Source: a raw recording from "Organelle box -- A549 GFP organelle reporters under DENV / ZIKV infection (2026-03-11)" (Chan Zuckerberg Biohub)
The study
Live A549 human lung adenocarcinoma cells, each well carrying one GFP-tagged organelle marker (MAP1LC3B, LAMP1, PNPLA2, RPL36, EDC4 or GOLGA2), were imaged in 3D every 6 h on a spinning-disk confocal. There were four conditions: two uninfected replicate wells, dengue virus and Zika virus. The collection allows organelle markers and cell appearance to be compared across conditions.

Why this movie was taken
It is one uninfected control field, from well B3, no virus added. Left panel: GFP-tagged PNPLA2, a marker for lipid droplets, as a maximum projection that may not span the whole cell depth, shown with gamma 0.7 and fixed contrast; the brightest parts can saturate. Right panel: the same field in label-free phase, one plane, reconstructed from brightfield. Scale 0.353 µm per pixel. There are only 4 frames, at 0, 6, 12 and 18 h after the first frame, so cells can move, divide or detach unseen between frames. Bleaching, drift and focus are not corrected. The machine-predicted nucleus and membrane channels are not shown. The field was not chosen for what it shows and may be uneventful; fields of one well may overlap.

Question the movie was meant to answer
Without virus, how do the PNPLA2 signal and the cells' number, shape and position compare across the four time points?

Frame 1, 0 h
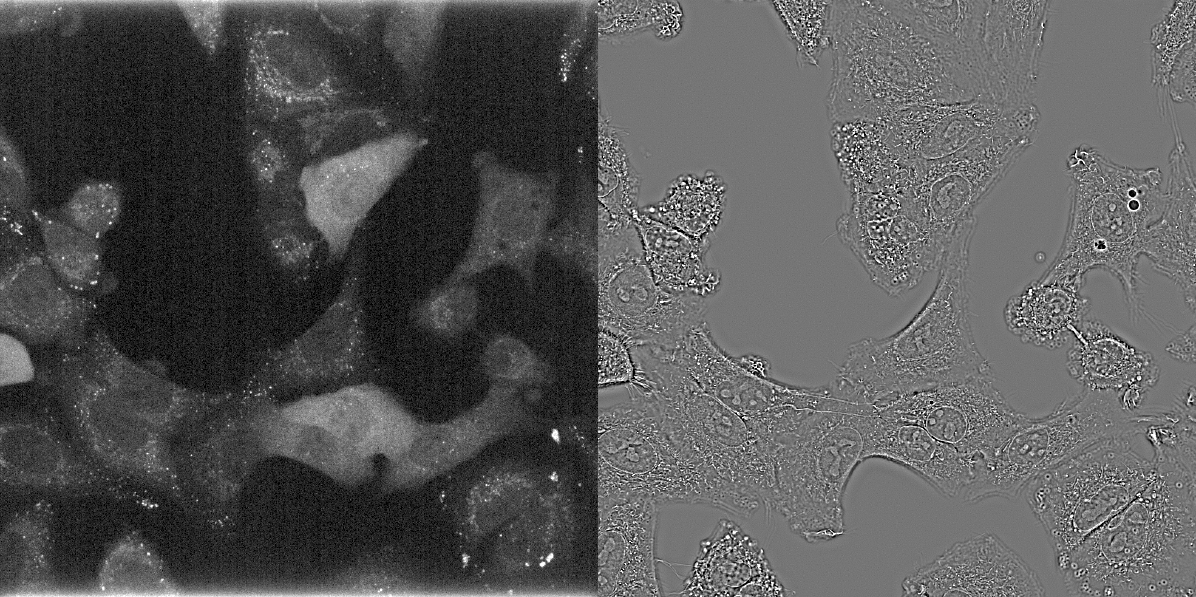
These are A549 lung adenocarcinoma cells, an epithelial line that spreads, crawls and divides on the substrate while storing surplus fatty acids as triacylglycerol in lipid droplets. PNPLA2 (ATGL) makes the first cut in that triacylglycerol, releasing a fatty acid for oxidation or membrane synthesis. In other work, it moves between droplet surfaces and an ER or cytosolic pool, with ABHD5 activating it and G0S2 [PMC3198459] or HILPDA [PMC5832925] restraining it. The GFP tag therefore reports where the lipase is and how much is present, not its activity. Because flaviviruses exploit host lipids, this uninfected well shows how far the marker and the cells vary without virus.

At the start the culture is subconfluent: flattened cells with clear nuclei and nucleoli join in patches and bridges, leaving roughly a third of the substrate bare to migrate into. The culture is probably already proliferating, because two compact, blebbing cells near the right edge are joined by a straight, thin rod, as expected of daughters still linked by an intercellular bridge. Both have interphase-like nuclei, so they are probably newly divided and not yet respread; a second compact, granular pair borders the left gap.

PNPLA2 already differs between neighbours. Several cells carry puncta around the nucleus or toward the periphery, consistent with lipase on small droplets, although no second lipid marker confirms this. A few others are filled with a strong diffuse signal and show few distinct puncta, probably because higher expression leaves much of the protein off droplets. One of these, cut by the left edge, has drawn in and trails fine retraction fibres.

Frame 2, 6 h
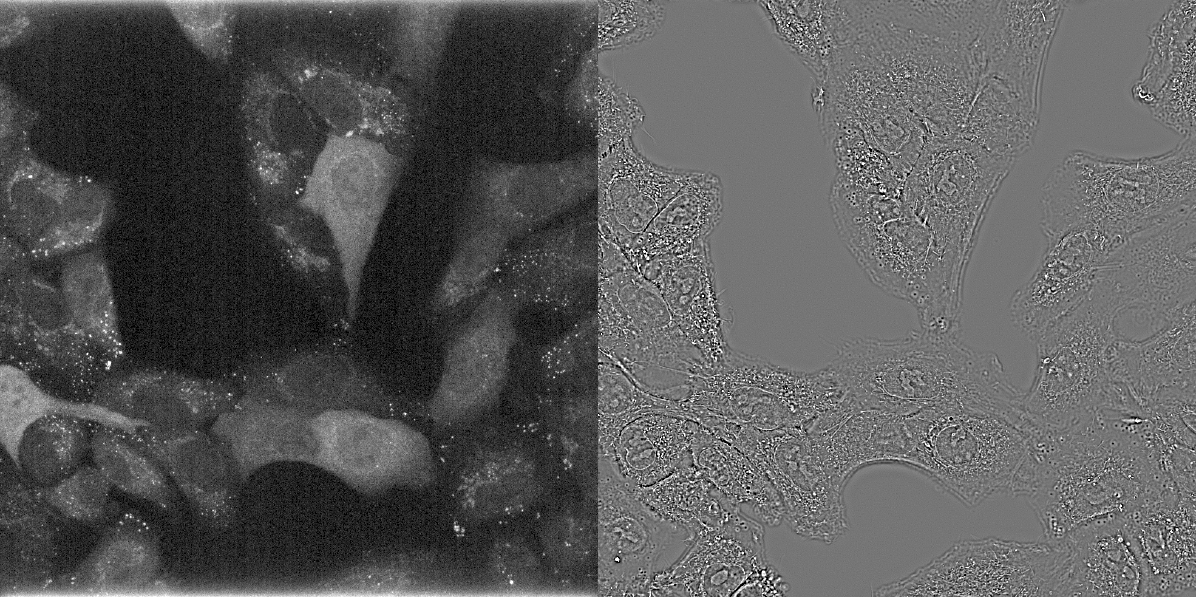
Over these six hours the culture spreads and rearranges into broader, better-connected sheets. On the right, flatter cells now occupy the area where the two compact, bridged cells sat, and the gap beneath has largely closed. If these are the same cells, they were newly divided daughters that respread, not dying cells: the linking bridge is no longer visible, as expected once abscission separates them, and one candidate keeps a granular cytoplasm with PNPLA2 concentrated at one end. Flattened cells also replace the compact pair on the left. The lower left is more crowded, through division, migration or both.

The strongly expressing cells are remodelling too: the upper one now tapers into a tail reaching the lower bridge, whose own upward arm has flattened, so the slender contact between the two islands persists while its cells change shape. The cell at the left edge, drawn in earlier, has spread and sent a long process between its neighbours. Actin-driven crawling and adhesion turnover probably underlie this.

PNPLA2 stays diffuse in these bright cells and punctate in many others, so expression differences seem to outlast shape change. Puncta gather near the nucleus and at one free-edge corner; their density per cell area barely changes, so there is no clear culture-wide shift of lipase onto or off droplets.

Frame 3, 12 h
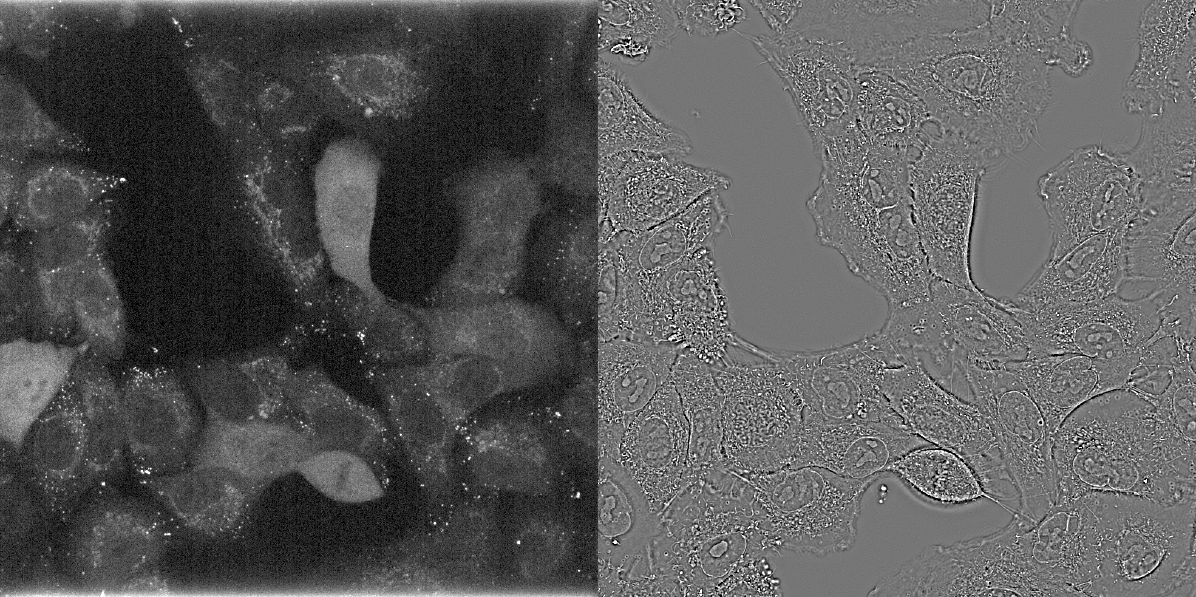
The culture keeps closing its gaps, and one strongly expressing cell is probably dividing. Beside the lower gap, that cell has drawn in from a broad, flat shape to a compact, phase-dense lens about 29 by 19 µm, with thin strands still tethering it. A band about 3.5 µm wide crosses its middle, carrying about 40% less PNPLA2 than the cytoplasm beside it, as expected if condensed chromosomes are aligned at a metaphase plate. This is the clearest mitotic figure so far, although no separation has been seen. Mitotic cells typically round by loosening adhesions and raising cortical tension, leaving retraction fibres. The band lies across the long axis, so the spindle probably points toward the tethered ends, as retraction fibres direct it in other cells [PMC4910015].

The slender contact between the upper island and the bridge has widened into a broad band of flat cells that also joins the right-hand sheet, through migration, spreading or unseen divisions. The upper bright cell has narrowed, its tail anchored in this junction. Its edges are phase-dense and its nuclear area is mottled without clear nucleoli, perhaps early chromosome condensation or only a thicker cell. The left-edge cell has probably withdrawn its long process, so such extensions are reversible.

PNPLA2 remains diffuse in the brightest cells, and in the left-edge cell it also fills the nucleus, outlining dark nucleoli. Elsewhere puncta cluster around nuclei, along one free edge and in the new junction, again without a culture-wide shift.

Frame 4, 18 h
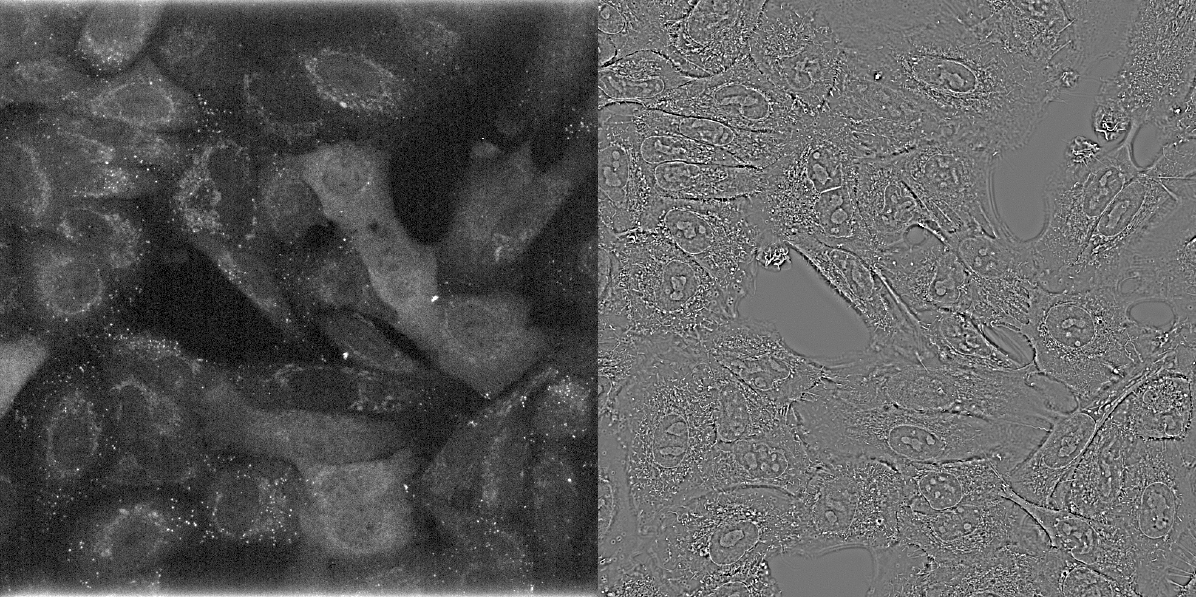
The culture approaches confluence as cells advance into its last spaces, with only about a tenth of the substrate still bare, and the suspected mitosis now looks completed. Where the phase-dense cell sat, a flat patch with the same diffuse PNPLA2 contains two neighbouring nuclei, consistent with respread daughters, although cytokinesis went unseen. The upper bright cell has become a longer, dimmer band that seems to contain two nuclei; with its mottled nucleus six hours earlier, it may also have divided. Spreading thinner or sharing protein between daughters could lower its signal. Bleaching alone explains this less well, because the average PNPLA2 level across cells has stayed nearly constant, although new synthesis could mask it.

The left and upper sheets now meet, reducing the large gap to a wedge lined by elongated cells; the lower and right gaps also shrink. Migration, spreading and proliferation probably all contribute. Three compact, ruffled bodies at free edges, with little PNPLA2, may be dying cells or remnants; similar bodies clung to edges earlier, so they need not mark new loss.

PNPLA2 forms perinuclear rims and mesh-like patches with scattered puncta, probably ER and droplet pools. Small puncta are about as dense per cell area as at the start, but the few largest, brightest clumps have thinned out, which could mean that large droplets are being used or divided among cells. Cell-to-cell differences persist, so over 18 h without virus, cell arrangement changes far more than the overall lipase pattern.

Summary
A549 cells grip the substrate through adhesions, crawl and spread by actin-driven protrusion, and divide, while lipid droplets buffer their fatty acids. PNPLA2 starts lipolysis when it sits on droplets, so its tag reports the lipase's location and amount, not its activity. At 0 h, patches of flat and compact cells left wide gaps, and one compact pair was joined by a thin rod, probably the bridge between new daughters. By 6 h, that bridge was gone, flatter cells occupied areas where compact cells had been, and one strongly expressing cell had grown a tail. By 12 h, the slender contact between the upper island and lower sheet had become a broad junction, and a bright cell had drawn in with a PNPLA2-poor band across its middle, probably a metaphase plate. By 18 h, two nuclei shared a bright, flat patch there, consistent with division, and the sheet was nearly confluent. Compact granular bodies clung to free edges both early and late. Throughout, most cells kept perinuclear or peripheral puncta, while a few stayed diffusely bright. Spreading, migration and proliferation probably closed the gaps together, since cells may also have entered the field.

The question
The movie answers this partly. Cell position and shape change clearly: patches at 0 h become connected sheets at 6–12 h and a near-confluent layer at 18 h, while compact cells give way to flat or elongated ones. Bare substrate falls from about 37% to 31%, 22% and 9%. Roughly 26 nuclei are distinguishable at 0 h and 43 at 18 h, a rise that A549 division every 21 h or so could supply [PMC4964947], but division and immigration cannot be separated. PNPLA2 keeps the same two patterns, punctate and diffuse, in all four frames; its average level and the density of small puncta per cell area barely change. The brightest cells dim by 18 h, and the largest clumps become scarcer. The steady average argues against bleaching alone, but focus, spreading, division or real loss could contribute. One field without a droplet stain cannot measure lipase activity or droplet content, or stand for the whole well.

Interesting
1. Diffusely bright cells carry signal over the nucleus nearly as strong as in the cytoplasm, whereas many weaker cells show darker nuclei (0–18 h). In the left-edge bright cell at 12 h, dark spots match its nucleoli, so some signal is truly nucleoplasmic and not only overlying cytoplasm. Excess lipase, or GFP cleaved from it, may enter the nucleus. Confidence is moderate for the location and low for the cause. Single z-slices and a GFP western blot would test it.

2. Bright cells show few distinct puncta, although the upper one has some at 0–6 h. Lipase may exceed the available droplet surface, or may have consumed the droplets, since overexpressed ATGL-GFP shrinks them in HeLa cells [PMC3138737]; the diffuse signal may also hide puncta. Confidence is moderate for the pattern and low for the cause. A neutral-lipid stain, with and without oleate loading, would distinguish these.

3. Large, bright puncta, obvious at 0 h in the lower-right cells and along the left free edge, become about three times scarcer per cell area by 18 h, while small puncta persist. Two other uninfected fields, one from a second well, lose their large puncta too. Droplets may be consumed or shared out as the cells grow, although some clumps may be debris, and bleaching and cell replacement compete. Confidence is moderate for the decline and low for the cause. Frequent lipid-dye imaging with an ATGL inhibitor, alongside unexposed control fields, would test it.

